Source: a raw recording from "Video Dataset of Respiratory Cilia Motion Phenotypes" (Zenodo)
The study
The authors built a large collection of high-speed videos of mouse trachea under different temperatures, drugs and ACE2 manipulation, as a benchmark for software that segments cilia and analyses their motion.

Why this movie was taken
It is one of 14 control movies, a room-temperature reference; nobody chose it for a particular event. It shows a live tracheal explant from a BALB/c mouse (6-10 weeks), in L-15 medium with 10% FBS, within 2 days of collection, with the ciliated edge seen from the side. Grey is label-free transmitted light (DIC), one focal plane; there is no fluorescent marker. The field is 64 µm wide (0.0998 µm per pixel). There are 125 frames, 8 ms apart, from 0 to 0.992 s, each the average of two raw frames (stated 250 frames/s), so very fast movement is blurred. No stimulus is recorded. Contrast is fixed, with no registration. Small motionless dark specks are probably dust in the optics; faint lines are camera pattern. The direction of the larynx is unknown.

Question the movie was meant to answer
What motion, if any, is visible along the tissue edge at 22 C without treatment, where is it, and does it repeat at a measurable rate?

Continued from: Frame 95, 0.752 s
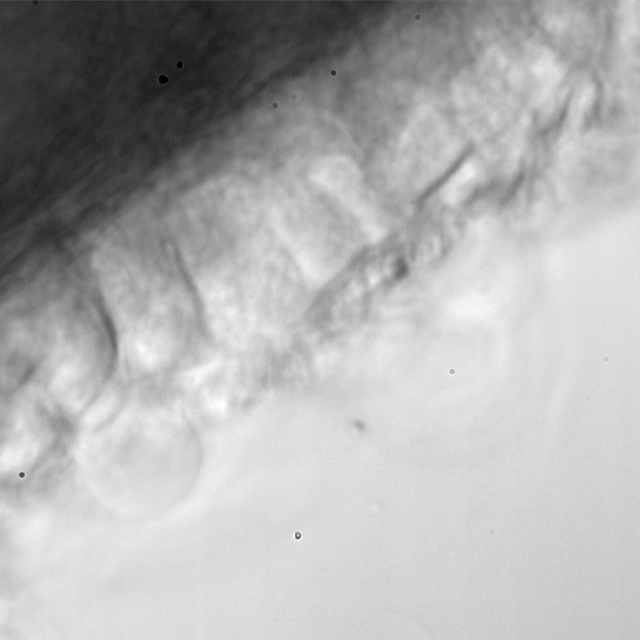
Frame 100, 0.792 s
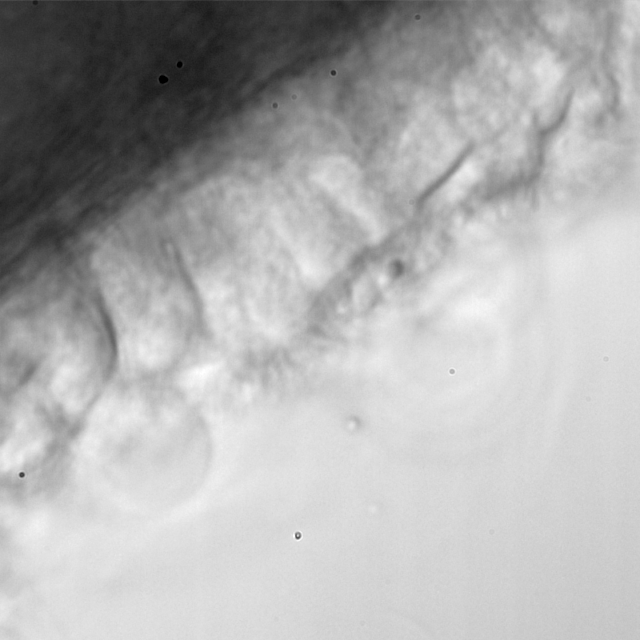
The middle-patch cilia finish their fifth cycle and start a sixth, but on the side away from the dome this beat ran slightly long. The looped margin is still open at 0.760 s and collapses only by about 0.776 s, with short dark shafts replacing it by 0.784 s. Both steps come about 0.16 s after their last occurrence, against about 0.14 s before. Up the edge, the curved shaft broadens into a band fringed with short parallel shafts, at that group's usual slower pace.

Nearer the dome, the fringe opens into beaded, outward-reaching shafts by 0.784-0.792 s, as at 0.640 s. The dense body blurs, then returns round within 0.5 µm, again favouring a granule or persistent tangle.

The dome's facing margin bulges almost 1 µm toward the patch, only about 0.14 s after its last, smaller bulge; earlier bulges came 0.2 s apart. Its rocking is irregular and matches no single ciliary group. The near particle moves about 0.6 µm toward the dome and changes focus, while the farther one nearly stops, so flow remains unsteady.

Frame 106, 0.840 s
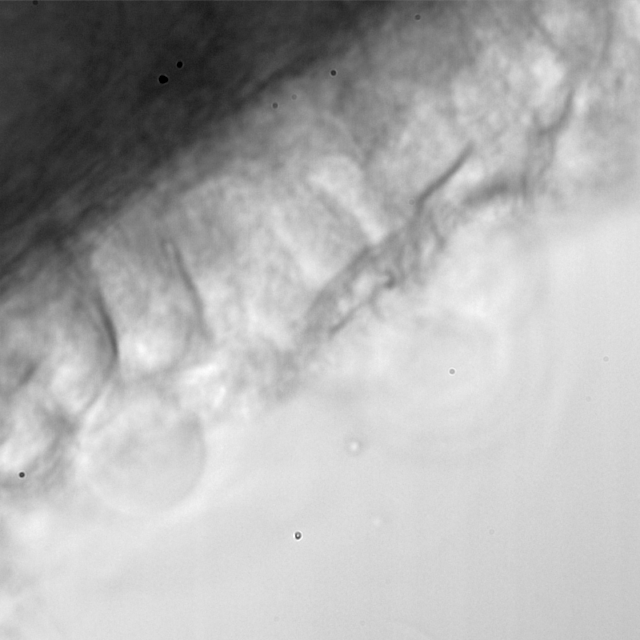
The middle-patch cilia advance through their sixth cycle with no clear further delay after the long beat. On the side away from the dome, short shafts lengthen by 0.808 s into near-parallel, curved elements that persist to about 0.832 s, roughly 0.15 s after the previous row. The dense body opens into its hook by 0.808-0.816 s and ends about 1.4 µm outward and toward the dome, repeating its earlier path at a similar interval. This still fits 7 Hz with some beat-to-beat variation.

From about 0.824 s a thin dark line sharpens along the outer margin, running from the hook toward the dome. It is probably several cilia bent low and overlapping, though power and recovery strokes remain indistinguishable. The fringe nearest the dome meanwhile blurs into a looser mass, so the stagger persists.

The dome rounds up as its bulged margin withdraws about 0.6 µm. After a brief pause, the near particle moves steadily, about 2 µm outward and toward the dome; the farther one moves about 1.4 µm the same way. Flow has resumed along its earlier oblique path, but fading with distance is not a consistent pattern.

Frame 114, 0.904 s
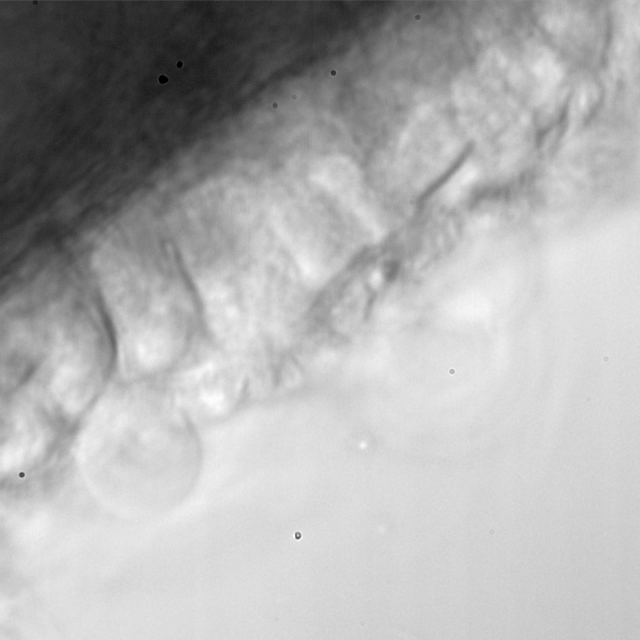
The middle-patch cilia carry their sixth cycle into the clump stage, a little later than a strict 0.14 s rhythm predicts. The hook thickens by 0.872 s and becomes a rounded dense body by about 0.896 s, about 1.1 µm nearer the cells and away from the dome. Clumps from 0.15 s to now average about 0.15 s apart, nearer 6.7 Hz, with the last two beats apparently longest. This slowing is local: the fringe nearer the dome returns near 0.87 s to the compact form it held near 0.61 and 0.74 s, keeping about 0.13 s per beat, near 7.5 Hz.

The thin line along the outer margin bows outward by 0.896 s, then gives way to a short slanted shaft at 0.904 s, probably cilia separating as they lift or leave focus. Beside the dome, outward streaks return by 0.896 s, about 0.176 s after the same pattern near 0.72 s, so that group still holds its slower, steady pace. Up the edge, the band stays broad.

The near particle first moves outward, then about 1 µm away from the dome, reversing its usual drift along the edge, while the farther one continues about 1 µm outward. That suggests an eddy superimposed on the net drift, although the near particle is also changing focus.

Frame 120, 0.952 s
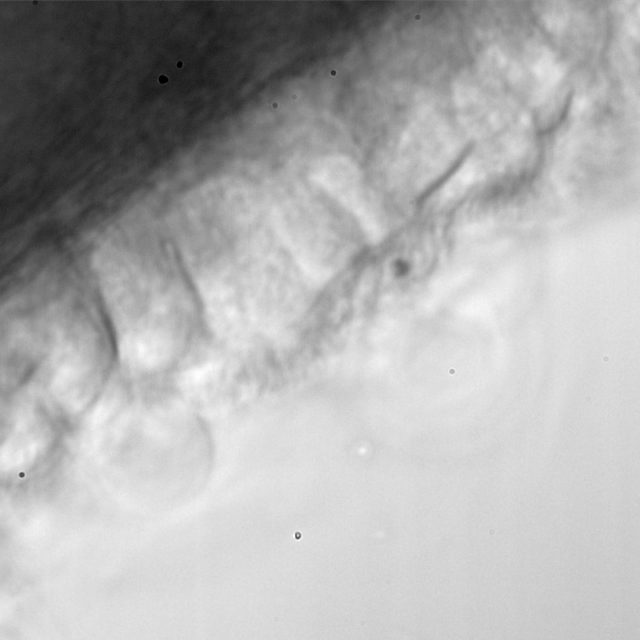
The middle-patch cilia finish their sixth cycle and begin a seventh at the slower recent pace. On the side away from the dome, short shafts emerge by 0.936-0.944 s and lengthen into a near-parallel, outward-curving row by 0.952 s. Nearer the dome, the slanted shaft fades by about 0.936 s and beaded, outward-reaching shafts follow by 0.944-0.952 s. Both changes come some 0.14-0.16 s after their last occurrence, so the rate stays near 6.5-7 Hz. The dense body darkens, stays round and shifts about 1 µm outward and away from the dome while shafts rearrange around it, again favouring a granule or tangle.

Fine streaks spread across the vesicle-like material, and the dome swings about 1 µm toward the patch, roughly 0.16 s after its last such bulge. Ciliary pushing remains plausible, though the dome has skipped beats. Farther up the edge, a curved element sharpens by 0.936 s, but it may belong to a different group.

Both particles slow to about 0.6 µm, outward and toward the dome, so the near one's reversal was brief.

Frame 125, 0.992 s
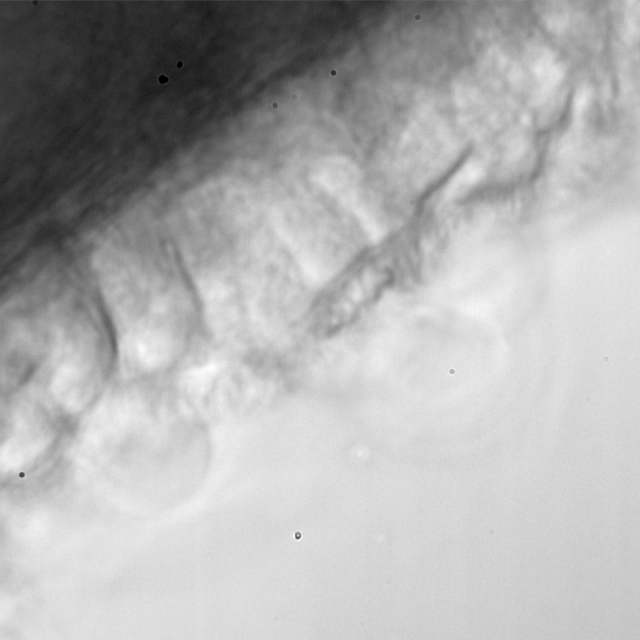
The middle-patch cilia run through the early part of their seventh cycle in the familiar order. On the side away from the dome, shafts gather into a near-parallel row by 0.976-0.984 s. The dense body opens into its hook by about 0.968-0.976 s and moves some 1.5 µm, mainly toward the dome. By 0.984-0.992 s the thin line running from hook to dome side returns, probably cilia bent low and overlapping. Both landmarks come about 0.16 s after their last appearance. Hook openings since 0.38 s average nearly 0.15 s, so this part of the patch beats at about 7 Hz, slightly slower late on.

Up the edge, the band sharpens again, continuing the slower cycle of that group.

The dome withdraws slightly and both particles barely move. The untreated explant therefore has rhythmic beating at 22 C, with each local group keeping its own rate. Phase moves along short stretches of the edge and the particles have drifted net outward and toward the dome, but the stroke direction and any tissue-wide wave remain unresolved.

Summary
Multiciliated cells of the tracheal lining turn ATP into motion: dynein slides microtubule doublets and bends each cilium. At 22 C, this explant's cilia were beating within the first 0.064 s and throughout the 0.992 s recorded, while the columnar cells beneath kept still. In the middle patch, shafts formed a near-parallel row, the outer margin closed, and a dense body condensed and opened into a hook. This recurred about every 0.14 s until roughly 0.7 s, then every 0.15-0.19 s on the side away from the dome; the half nearer the dome kept about 0.13 s. Other groups kept their own rates: about 0.18 s beside the dome and up the edge, and 0.09 s beyond the dome. On the far side of the middle patch, a dark front repeatedly slid about 5 µm away from the dome at roughly 50 µm/s, clearest in the first 0.65 s, as in a local metachronal wave or a slow sweep of shafts. The dome rocked about 1 µm irregularly, probably pushed by cilia or flow. Two particles in the medium, the first visible from about 0.25 s, drifted unevenly outward and toward the dome.

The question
The movie answers most of this. Ciliary motion runs along the apical edge and repeats measurably, but not at one rate. From the dome outward, the main rhythm is about 5.6 Hz beside the dome, 7.6 Hz in the nearer part of the middle patch, 6.8 Hz in its far part, and 5.4-6.4 Hz up the edge. Across the base of the dome, on its other side, a band repeats at about 11 Hz; this could be an 11 Hz beat or two passes per slower beat. One second holds only five to eleven cycles, so each rate is good to about half a hertz. Most are below the mean of 12.6 Hz reported for mouse trachea at 22-24 C in the same medium (PMC4199259). The power-stroke direction and any wave crossing the whole tissue remain unresolved, and no other temperature is shown.

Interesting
Neighbouring groups a few tens of micrometres apart differ in rate. Local coupling without tissue-wide locking would explain it; so would uneven damage, load or focus. A longer recording, with the surface also viewed from above, would show whether the rates drift together.

A dense round body shuttles about 1.5-2 µm with the beat yet stays in the patch. It may be a mucus granule or debris held by cilia, or a tangle of shafts. Mucin or membrane staining, or a gentle wash, could distinguish these.

Both particles travel obliquely, with a net drift along the edge toward the dome about as large as the outward part in the nearer one (near 15 µm/s overall). Ciliary flow is plausible; background drift is not excluded. Tracking added beads with beating reversibly stopped would test it.

The dome swings toward the patch at intervals of 0.2 s early and about 0.14-0.15 s later, following no single group. It could be a bleb or swollen cell; I am moderately confident it is soft. Membrane and viability dyes would identify it, and tracking its margin while cilia are slowed would test what drives it.

